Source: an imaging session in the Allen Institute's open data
# When the mouse runs, its eye moves: gaze, gain and the grey gaps in deep visual cortex

Running is known to strengthen responses in a mouse's primary visual cortex. In this patch of deep excitatory neurons it raised total activity by about 70%, yet it seemed, on balance, to do nothing for the cells' responses to their favourite pictures. Some cells answered far more strongly when the mouse ran, about as many were weakened, and the median cell was unchanged.

The explanation lay largely in the eye. When this mouse started to run, its eye nearly always jumped to one side and stayed there, so the same photograph fell on a different part of the retina. Most cells that running appeared to suppress had probably just lost their stimulus. With the eye in the same place, the large majority responded more strongly in the running, aroused mouse.

The patch also held cells with the opposite timing. A tenth of its cells fired mainly in the grey gaps between pictures, and they produced almost a third of its detected activity.

## The circuit and the experiment

Each neuron in primary visual cortex responds to patterns within a small region of the retina, its receptive field. Its output also depends on recent stimulation, local inhibition and arousal. The 192 excitatory cells here, a few of which may be dendrites or duplicates, lay 375 µm deep in a field about 350 by 400 µm. That is probably upper layer 5, a main output layer, although depth alone cannot exclude lower layer 4.

The cells made the calcium indicator GCaMP6f and were imaged 31 times a second with a two-photon microscope. "Response" below means the percentage rise in a cell's fluorescence (ΔF/F), after removing the glow of the surrounding axons and dendrites, the neuropil. "Event activity" is the summed size of detected calcium transients, a measure that favours bursts of spikes.

The mouse, a four-month-old male, was head-fixed on a running disc. It had been trained to lick for water when a repeating picture changed, and had seen these eight photographs in 13 earlier sessions. This was its first passive session, with the spout withdrawn. For an hour, pictures flashed for 250 ms with 500 ms of grey between them. The picture changed 354 times, and 174 flashes were omitted. Five minutes of grey came before and after, followed by ten showings of a 30-second film.

The mouse ran during 32% of flashes, typically at 31 cm/s, and was still during 64%. Its pupil was about a third wider when it ran. All measurements below come from this one session.

## 1. A sparse code with no local map

Seventy-four cells (39%) answered at least one picture with a reliable rise of more than 2%. I call them picture cells. The boundary is soft: 134 cells passed a 1% criterion and 41 passed 5%. Forty picture cells responded to a single picture, 22 to two, and none to more than four. Their signal began rising about 65 ms after onset and was halfway up by 100 ms. The population identified the picture on 91% of held-out flashes, against 12.5% by chance.

Neighbours were scarcely more alike than distant cells. Beyond 20 µm, similarity of picture preference was almost unrelated to distance (rank correlation −0.04). Cells with the same favourite picture fluctuated together from flash to flash more than other pairs (correlation 0.06 against 0.01), and they did so equally at 20–50 µm and beyond 200 µm. Shared input, including the shared effect of eye movements, probably matters more than proximity.

The quiet cells were mostly capable of responding. Of the 98 that were neither picture cells nor the gap cells described below, 57 followed the film repeatably. Together the 98 were three times as active during the closing film as during the flashes, with the mouse still and the pupil equally wide. Eight static pictures probably miss the features these cells need, though long familiarity may also have weakened their responses.

## 2. The eye predicts which cells running seems to suppress

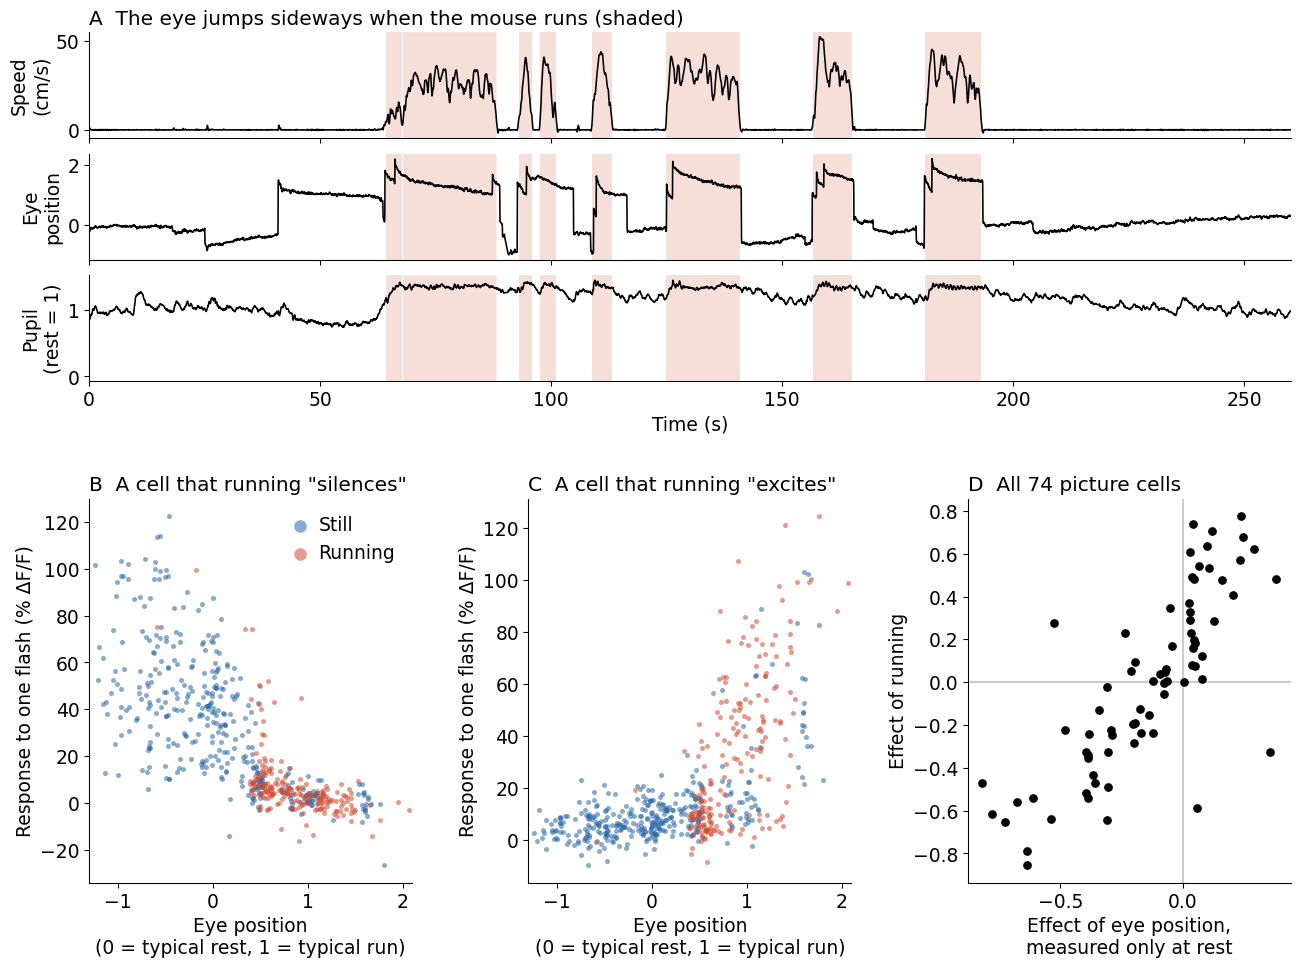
At 57 of 62 clear starts of running, the eye shifted horizontally in the same direction, and it never made a comparable shift the other way (panel A). The jump typically came within a fifth of a second of the start. The eye returned within three seconds at 45 of 64 stops. The usual running and resting positions differed by about a quarter of the resting pupil's width, probably several degrees of visual angle. Saccades in head-fixed mice are known to accompany attempted head turns (Zahler and colleagues, 2021, eLife), so this may be part of the animal's running posture.

Running significantly strengthened 22 picture cells and weakened 25, the latter to a median of 36% of their resting response. But the eye also moved at rest, and it sat in the running position for 442 flashes while the mouse was still. The cell in panel B fell almost silent whenever the eye was there, whether or not the legs were moving. The cell in panel C did the opposite.

A cell's dependence on eye position, measured only at rest, predicted its running effect (panel D). Nearly every weakened cell also responded less at rest when the eye was in the running position. Among strengthened cells, the eye's influence was usually slight. Across all 74, the rank correlation was 0.73 when the two effects came from separate trials, a value that none of 200 time-shifted eye records reached. Eye position accounted for an average 15% of the flash-to-flash variance in held-out responses, running for 9% and pupil size for 6%. Single saccades were enough: after 31 of 38 saccades made at rest during repeats of one picture, the cells' responses shifted in the predicted direction.

The brain also moved when the eye did, and cells slipping out of focus could mimic all this. Yet a cell that dims should dim for every picture. Among 34 cells that answered several pictures, the running effect for one picture did not predict that for another (correlation −0.07). Ten were significantly strengthened for one picture and weakened for another. One cell's response to its best picture fell from 35% to 8% during running, while its response to a different picture rose from almost nothing to 8%. Allowing for brain motion within the imaged plane left the link with eye position intact.

The probable mechanism is geometric. The eye carries each receptive field across the photograph, onto an edge that suits the cell or off it. I could not confirm this, because the receptive fields were not mapped and the pictures were not available.

## 3. Beneath the eye movement lies a widespread gain

Across all flashes of its favourite picture, the median picture cell's running response was 1.01 times its resting response, or 1.17 times if running and rest had equal weight in choosing the cells. At matched eye positions the ratio was 1.55, and 63 of the 74 cells were stronger during running. The 25 "suppressed" cells lost their suppression altogether: as a group they responded about 1.25 times as strongly as at rest.

The eye explained much less of the enhancement. The 22 strengthened cells responded 2.5 times as strongly during running, and still 2.1 times with the eye matched. So losses mostly followed gaze, while gains mostly came with the active state. The population also identified pictures better during running, on 97% of flashes against 88%.

Arousal probably supplies part of this gain. The resting eye reached the running position mostly when the pupil was small, so the matched comparison sets running against low arousal. Even at rest, with the eye matched, responses were about 1.5 times as strong with a wide pupil as with a small one. How much running adds beyond arousal is uncertain, because few resting flashes combined a wide pupil with the running eye position. Estimates ranged from about 1.3 times to the full gain.

Other work shows that locomotion raises the visual responses of pyramidal cells and recruits several classes of inhibitory neuron (Pakan and colleagues, 2016, eLife). This session cannot identify the pathway. It does show how a broad gain, combined with a habitual eye movement, can look like two opposing classes of cell.

## 4. Twenty cells fill the gaps

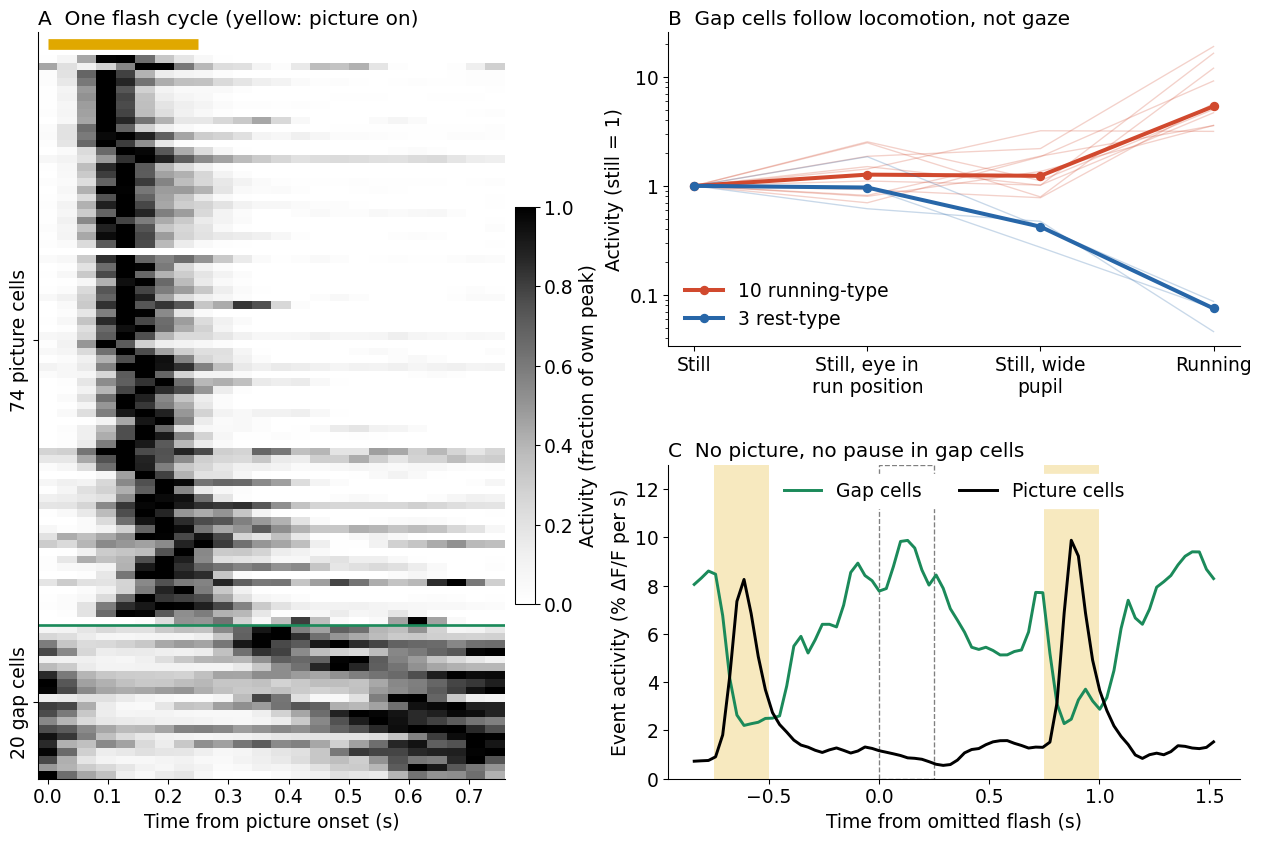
Twenty cells were significantly more active between pictures than during them, by about threefold in held-out trials. These gap cells made up 10% of the population but produced 32% of its event activity during the flash hour. Some peaked 100 ms after the picture vanished, while others climbed until the next one arrived (panel A).

Each picture cut their activity to 29% of the level seen when a flash was omitted (panel C). As a group they did not pause for a missing flash, so the pause is imposed by the picture and is not timed internally.

Their firing depended on what had just been shown. Eighteen of the 20 distinguished among the preceding pictures. In the last 200 ms of grey, the gap cells alone identified the vanished picture on 27% of flashes during running and 18% at rest. That is above the 12.5% expected by chance, but it is a faint trace. It could no longer be detected in the population by the later part of an omission, about a second after the picture ended.

Most gap cells belonged to one behavioural state (panel B). Ten were at least three times as active during running, with a median of 5.4 times. At rest, neither the running eye position (1.3 times) nor a wide pupil (1.2 times) reproduced this. Three others were nearly shut off by running, falling to 7% of their resting activity. Unlike the suppressed picture cells, these three were not silenced by eye position, though a wide pupil more than halved their activity. Largely different cells therefore filled the gaps during running and rest.

The ten running-type cells were not merely reporting locomotion. With the mouse running, they were four times as active in the gaps between flashes as before a steady grey screen. My guess is that pictures inhibit them and they rebound on release, with behavioural state deciding which cells reach threshold. A response to the disappearance of particular light or dark patches would also fit.

In the upper layers, this pattern is known mainly from VIP inhibitory neurons, which ramp up between familiar pictures. It was rare in excitatory cells there (Garrett and colleagues, 2020, eLife). Electrical recordings in the same task, however, found such cells among pyramidal neurons too, and more often in deep layers (Nitzan and Buzsáki, 2025, Science Advances). The deep excitatory minority here fits that pattern.

## 5. A change outlasts the picture mainly during running

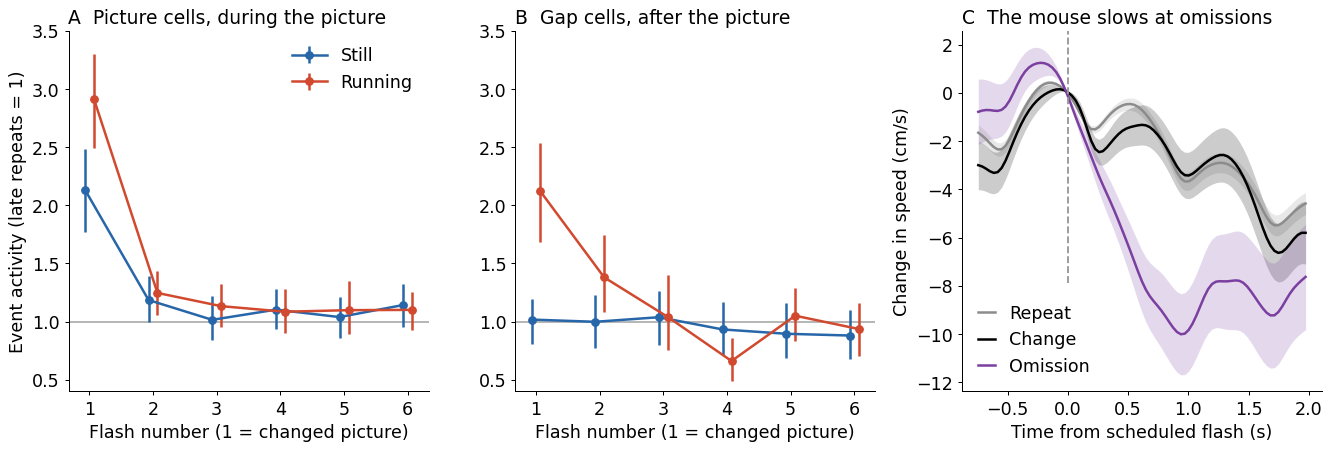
Even with no reward on offer, a changed picture drove more activity than a repeated one. On average 14 of the 192 cells produced an event at a change, against 5 at a late repeat (the fifth showing onward). Event activity in picture cells rose 2.1-fold at rest and 2.9-fold during running. Most of the excess was gone by the second flash (panel A; bars show 95% intervals).

Event detection magnifies such differences. In fluorescence, allowing for the afterglow of the previous flash, cells responded only 1.3 times as strongly when a picture that drove them well first appeared, in either state. Their responses to other pictures, which averaged under 1%, grew 2.3-fold. Repetition thus took about a quarter off the strong responses and proportionally more off the weak ones.

During running, the excess carried on into the grey (panel B). Gap cells were then 2.1 times as active after a change as after a repeat (95% interval 1.7–2.6), and 18 of the 20 shifted in that direction. At rest the ratio was 1.0 (0.8–1.2). Fluorescence showed the same contrast between states. The other cells, though far quieter in the grey, also doubled their event activity there during running, so gap cells supplied only about two-fifths of the late excess.

Adaptation of the inputs is the simplest account of the early effect. A network with depressing synapses reproduces features of both neural activity and mouse errors in this task (Hu and colleagues, 2021, PLoS Computational Biology). The late effect showed no sign of being a rebound from deeper suppression: in the running mouse, gap cells were already more than twice as active during a changed picture as during a repeat. My guess is that a fresh picture delivers extra excitation, which lingers in the circuit when the animal is active.

## 6. The mouse reacts to omissions, but these cells barely do

A missing flash produced no population burst. Event activity during an omission was 92% of that in the preceding grey. Only three cells climbed clearly, all of them gap cells. All three were also more active on the steady grey screen than during the flash hour, so they may simply prefer uninterrupted grey. This agrees with the electrical recordings, which found no distinct omission response in visual cortex (Nitzan and Buzsáki, 2025).

The animal's legs did register the omission (panel C above), as that study also found in both rewarded and passive mice. Its speed rose and fell by about 2 cm/s with each flash cycle, beginning to fall before the picture appeared and recovering afterwards. When no picture came, the mouse kept slowing. Averaged from about half a second to a second after 50 omissions during running, it had lost 8.7 cm/s, against 2.3 after repeats and 2.4 after changes. It happened to be slowing slightly more before those omissions, but an extra 5 cm/s remained after allowing for that.

The once-rewarded changes therefore excited these cells while barely altering the running, and omissions did the reverse. Perhaps the mouse kept a trained habit of braking for each flash and accelerating once it had seen it. Behaviour of that kind would need no special error signal from these cells.

## 7. A slow rhythm appears at rest, and vision strengthens it

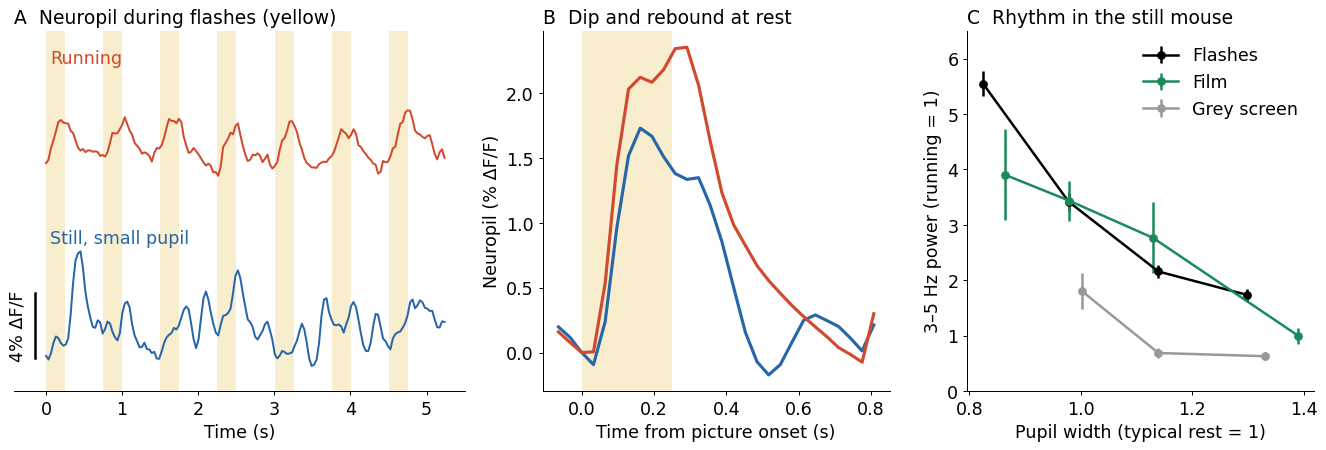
During running, the neuropil rose and fell once per flash. When the mouse sat still with a small pupil, it broke into faster waves (panel A). Even the average response rang, dipping about 270 ms after the picture ended and rebounding at about 400 ms (panel B).

Apart from that average response, power at 3–5 Hz was about 5.5 times the running level when the pupil was smallest, and 1.7 times when the still mouse's pupil was widest (panel C). The excess was greatest near 3.5 Hz. Opposite sides of the field moved together in this band (correlation 0.91). Brain motion is an unlikely source, since it was weakest when the waves were strong. Cell bodies showed the rhythm only faintly, but subtracting the neuropil would also remove any rhythm they shared with it.

Vision enlarged the waves. They grew as the pupil narrowed even on a grey screen, but at the same pupil size grey produced only a third to a half as much power as the flashes. Flashes also doubled the weak power in this band during running, so their boost was not peculiar to rest. The film produced nearly as much as the flashes, so the waves did not depend on the flash timing.

Familiar stimuli are known to evoke oscillations near 5 Hz in the membrane potential of visual cortical neurons (Gao and colleagues, 2021, Journal of Neuroscience). That paper treats brain state as a secondary influence. Here state mattered greatly, and the less familiar film also sufficed. A loop between thalamus and cortex that rings when driven at low arousal is a plausible source, but the thalamus was not recorded.

## What this patch of cortex reports

These cells sent out two alternating messages. Picture cells reported what lay on their part of the retina, more strongly when it had just changed and when the animal was active. Gap cells then carried a weaker trace of the picture through the grey, with behavioural state selecting which of them fired.

The fractions belong to one field in one mouse, and the sideways gaze may be this animal's own habit. Running, pupil and eye position varied naturally, so their separation rests on the moments when they disagreed. Those moments were enough to show that a cell which falls silent during running need not have been inhibited: the eye may simply have moved.

